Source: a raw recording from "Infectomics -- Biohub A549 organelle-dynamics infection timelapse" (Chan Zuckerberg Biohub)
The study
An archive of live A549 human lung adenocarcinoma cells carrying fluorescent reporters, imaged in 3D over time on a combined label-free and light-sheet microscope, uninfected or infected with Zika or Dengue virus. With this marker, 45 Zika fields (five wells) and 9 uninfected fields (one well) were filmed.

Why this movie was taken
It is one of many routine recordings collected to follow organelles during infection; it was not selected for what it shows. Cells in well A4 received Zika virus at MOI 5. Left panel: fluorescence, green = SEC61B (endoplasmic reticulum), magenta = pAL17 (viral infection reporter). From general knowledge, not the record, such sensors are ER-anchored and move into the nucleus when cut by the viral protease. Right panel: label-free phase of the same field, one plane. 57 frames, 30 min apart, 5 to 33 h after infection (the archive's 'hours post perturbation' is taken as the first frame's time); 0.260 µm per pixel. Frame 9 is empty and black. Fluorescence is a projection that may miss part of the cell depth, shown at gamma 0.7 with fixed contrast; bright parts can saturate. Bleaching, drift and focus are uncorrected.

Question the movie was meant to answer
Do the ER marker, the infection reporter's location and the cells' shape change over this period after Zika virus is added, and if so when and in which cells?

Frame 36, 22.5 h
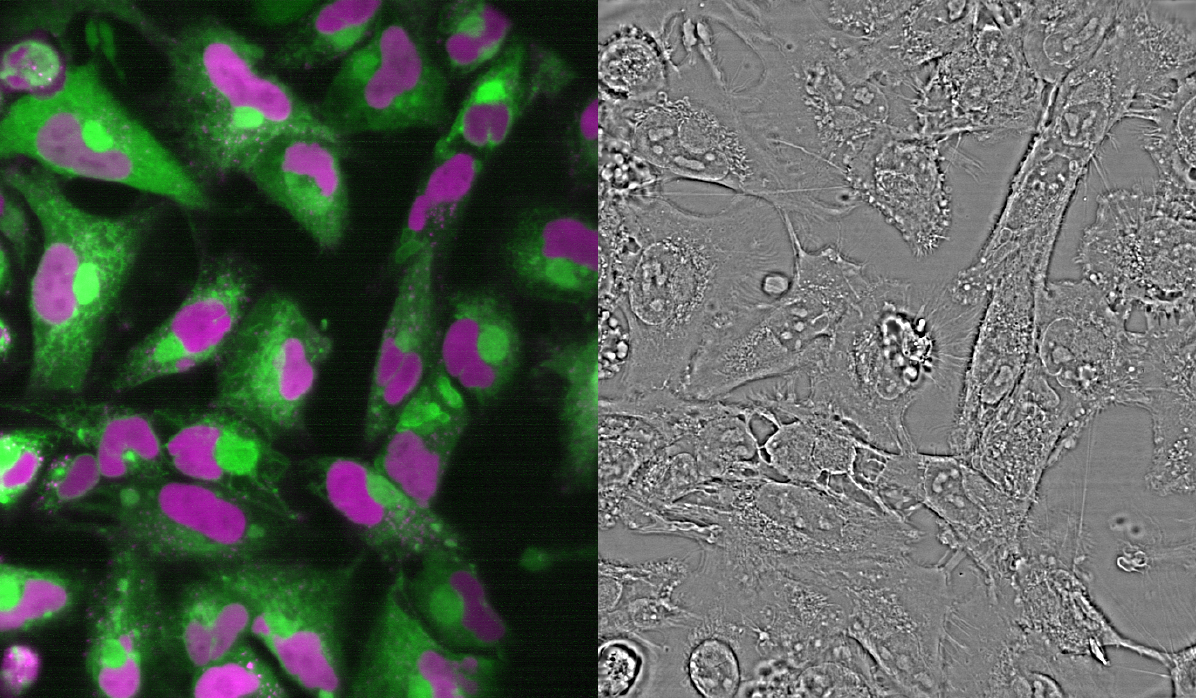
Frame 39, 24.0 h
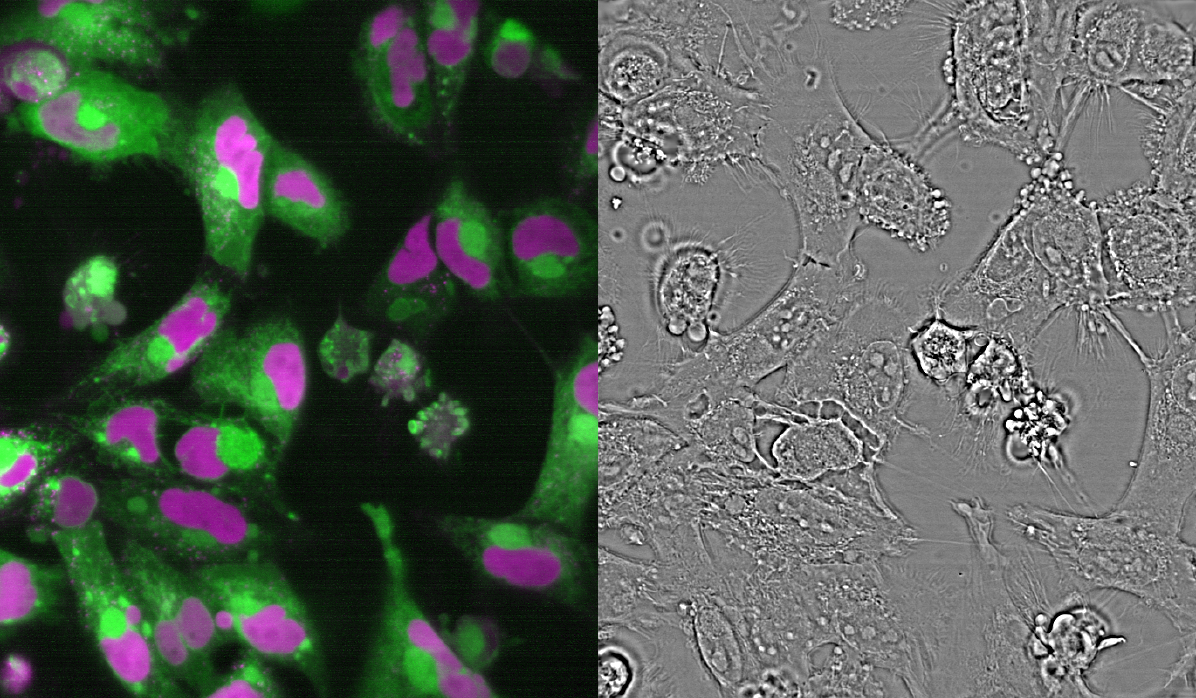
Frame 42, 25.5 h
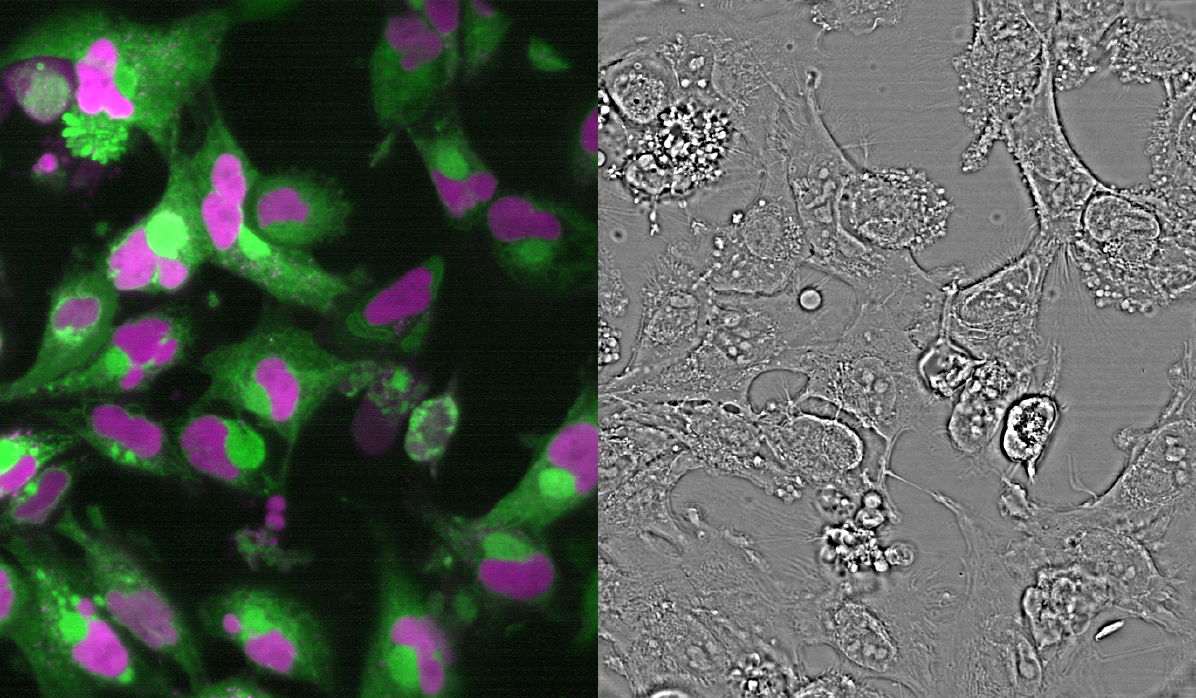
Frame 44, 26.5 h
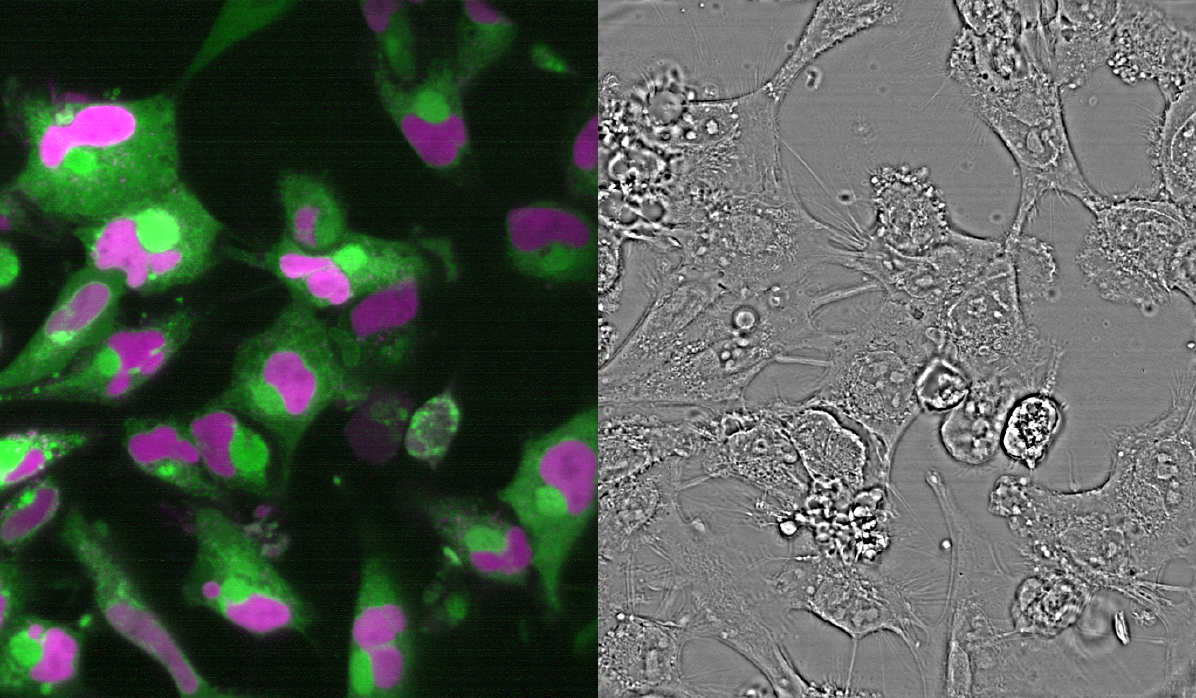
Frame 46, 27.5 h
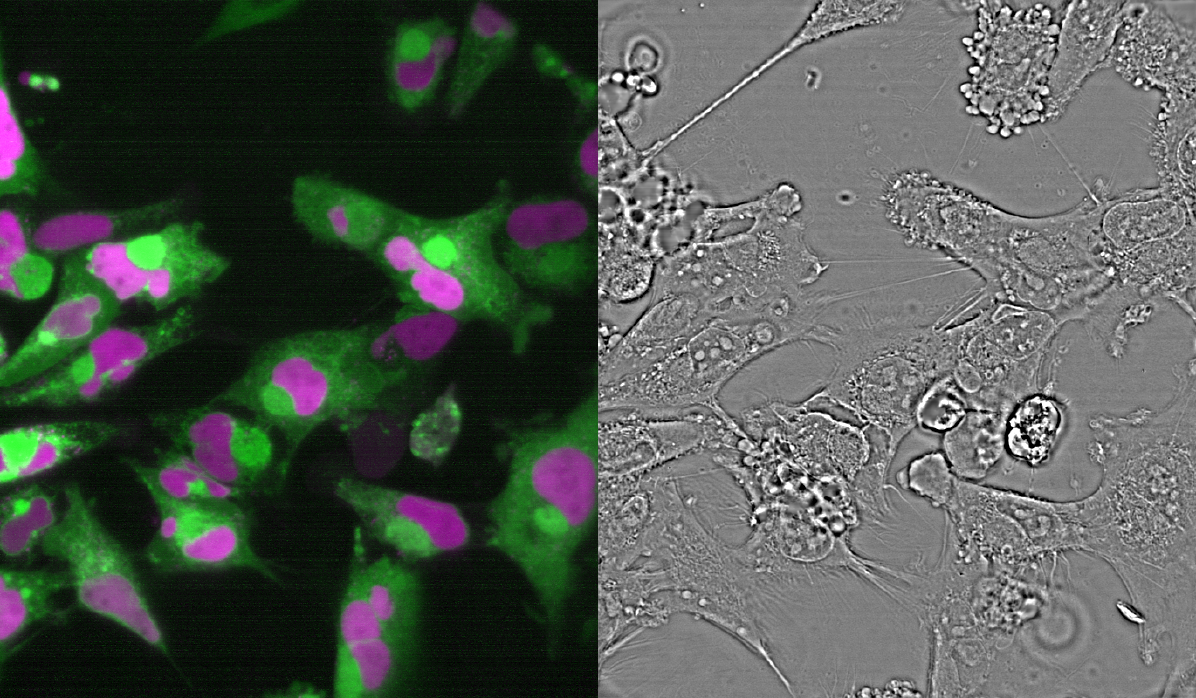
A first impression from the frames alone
The sisters differ strongly in nuclear pAL17: the one with the ER mass has a much brighter, multilobed nucleus. Before division the mother's nucleus was pale. At 25-25.5 h the daughter holding the mass has a very bright, several-lobed nucleus, while the sister's nucleus is dim with a thin ER rim. A soluble pool should divide roughly evenly. Possible causes (inference): the inherited mass carries protease that frees more reporter, the mass daughter took more chromosomes and cytoplasm, or it is simply thicker. Its lobes last to the end of the movie, whereas an early lobed daughter smoothed within about an hour, so missegregation or physical pinning is worth testing.

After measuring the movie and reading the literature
One infected sister gets twice the nuclear signal
In one of eight measured divisions of Zika-infected cells, the daughter that kept a large ER clump had about twice the infection-reporter signal in its nucleus as its sister; the other divisions differed by 1.5-fold or less, no more than uninfected sisters did, and the cause is untested.

The tests that would settle the cause, 3D totals, DNA content and protease inhibition, cannot be run on these projected movies. What can be said is narrow: one of eight measured infected divisions gave a two-fold difference between sister nuclei.

In that division a cell with a dense ER mass enters mitosis between 22.5 and 23.0 h, rounds up, and leaves two attached daughters by 24.5 h. One holds the mass; the other has only a small ER clump. The lineage is unbroken. Nuclear pAL17, after undoing the gamma, is 683 against 301 at 25.0 h and 715 against 369 at 26.0 h, and patch ratios stay at 1.7-2.2 to 29 h. Bleed-through is about 2% or less. Clipping affects only the last ratios and makes them lower bounds.

Two parts of the first reading fail. The mother's nucleus was not dim; green overlay made it look pale. And cytosolic reporter began about equal in the sisters, 151-164 and 167-170. At that time the mass daughter's nucleus was already importing, while the sister's chromatin was still wrapped in ER fragments.

The cause is untested. Unequal division of cytoplasm, with an import head start, is my preferred inference. Against it, by 26.0 h the nucleus-to-cytosol ratio is similar in both sisters (about 12 and 13), which suggests a larger reporter pool in the mass daughter, by inheritance or by continued release. Whole-cell projected magenta rises in that daughter and not in its sister, but the same measure falls about 70% in the rounded mother and recovers, so it cannot stand for amount. The projection could therefore have produced the apparent totals and some of the intensity difference; it is less likely to produce a two-fold difference lasting hours, since nuclear green differs only 1.1-1.3x.

Does an inherited mass predict a bright nucleus? Of four divisions where one daughter alone took a compact mass, one gives two-fold, two give 1.05-1.5 with the difference shrinking over time, and one gives none (0.97-1.13). Three further pairs with unequal ER give 1.04-1.5, and one without a clear mass 1.0-1.1. Four uninfected pairs also differ by up to 1.5-fold. In the A3 mass division the cytosols were already unequal (62 and 31), so the equal start is not general.

A neighbour touching an ER mass was lobed without dividing, so indentation can explain the lobes. The record reports none of this. The nearest paper opened follows a similar reporter in dengue-infected cells; its returned passages do not cover sisters.

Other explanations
1. More reporter released on the mass side (inherited protease). For: projected whole-cell magenta rises 1481 to 2887 in that daughter (frames 40-43) while the sister stays 834-1095; its cytosol stays higher later (74 vs 40-56 at frame 42, 68 vs 32-36 at 43; the mass-side patch holds more ER); mass magenta falls 413 to 154 by frame 50. Against: about 160 of that 413 is overlying cytosol; much of the whole-cell rise comes within 30 min as the nucleus reforms; division B has a very clear mass and no difference (0.97-1.05 in a check, 1.05-1.13). About 30%.
2. Projection, thickness or focus. For: totals are not conserved (2539, 2012, 1058, 716, 2576 at frames 36-40); the mass daughter was compact; a thinner nucleus can read dimmer in a projection. Against: persistence after spreading; nuclear green only 1.1-1.3x apart. About 15% as main cause.
3. Chromosome missegregation. For: lobes and size. Against: no DNA label; more nuclear volume alone would dilute a fixed pool; a neighbour touching an ER mass was lobed without dividing from frame 18 on, so indentation can explain shape. About 10% as sole cause.
4. Transfer through the midbody. The sister's projected total falls by about 260 at most, the mass daughter's rises by about 1400, on a measure that is not conserved. About 5%.
5. The bright cell migrated in: excluded by the lineage.

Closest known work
Nearest opened: PMC9640912 (opened, passages only): dual ER and protease-cleaved nuclear reporter during dengue infection of U2OS cells. Same: nuclear reporter rising in single cells beside an ER marker. Differs: dengue; the passages returned contain nothing on sister cells. Left as new: one unequal sister pair after division of a Zika-infected cell with an ER mass.
Not opened, listings only: PMC5850402 (real-time Zika reporter); PMC5180086 (Zika and mitosis abnormalities in neural progenitors); PMC9066052 (ER-rich membranes ensheath misaligned chromosomes and promote missegregation; no infection); PMC8491657 (unequal sister nuclei in fly neural stem cells); PMC7354628 (NS2B3 and nuclear pore proteins). None of the openings shown describes this.

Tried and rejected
All sister ratios, daughter with more ER first (a check segmented; a check patch). B: 0.97-1.05; 1.05-1.13. C: 1.05, 1.46, 1.37, 1.17 (frames 31-34); 1.32-1.41. D (A3): 1.24, 1.50, 1.50, 1.40, 1.24 (frames 37, 38, 39, 40, 42); 1.35-1.47. E (A3): 1.11-1.27; 1.04-1.16. G (B4): 1.14-1.36; 1.23-1.44. I (B3): 1.06-1.41; 1.22-1.50. H (B2, no clear mass): 1.00; 1.10. E and G have more ER rather than a compact mass; in I both daughters got a mass. So C and D differences shrink with time. Uninfected, arbitrary order: U1 1.29, U2 0.79 then 1.18 (sign flips between frames, so patch error is about this large), U3 0.71 and 0.67, U4 1.41. My earlier statement that all seven were brighter was too strong (B includes 0.97). In D at frame 36, cytosol was not equal (62 mass side, 31 sister; nuclei 305 and 219), so an equal start is shown only in A. Whole-cell totals rejected as a conservation test (about 70% loss in the rounded mother). Several masks in B, C, G and I merged with neighbours or the ER, and late totals there are unusable. The sister's frame 47 core (202) is a misplaced patch. A lower A3 pair (frames 39-42) was seen, not measured. Divisions were picked by eye, not blind.

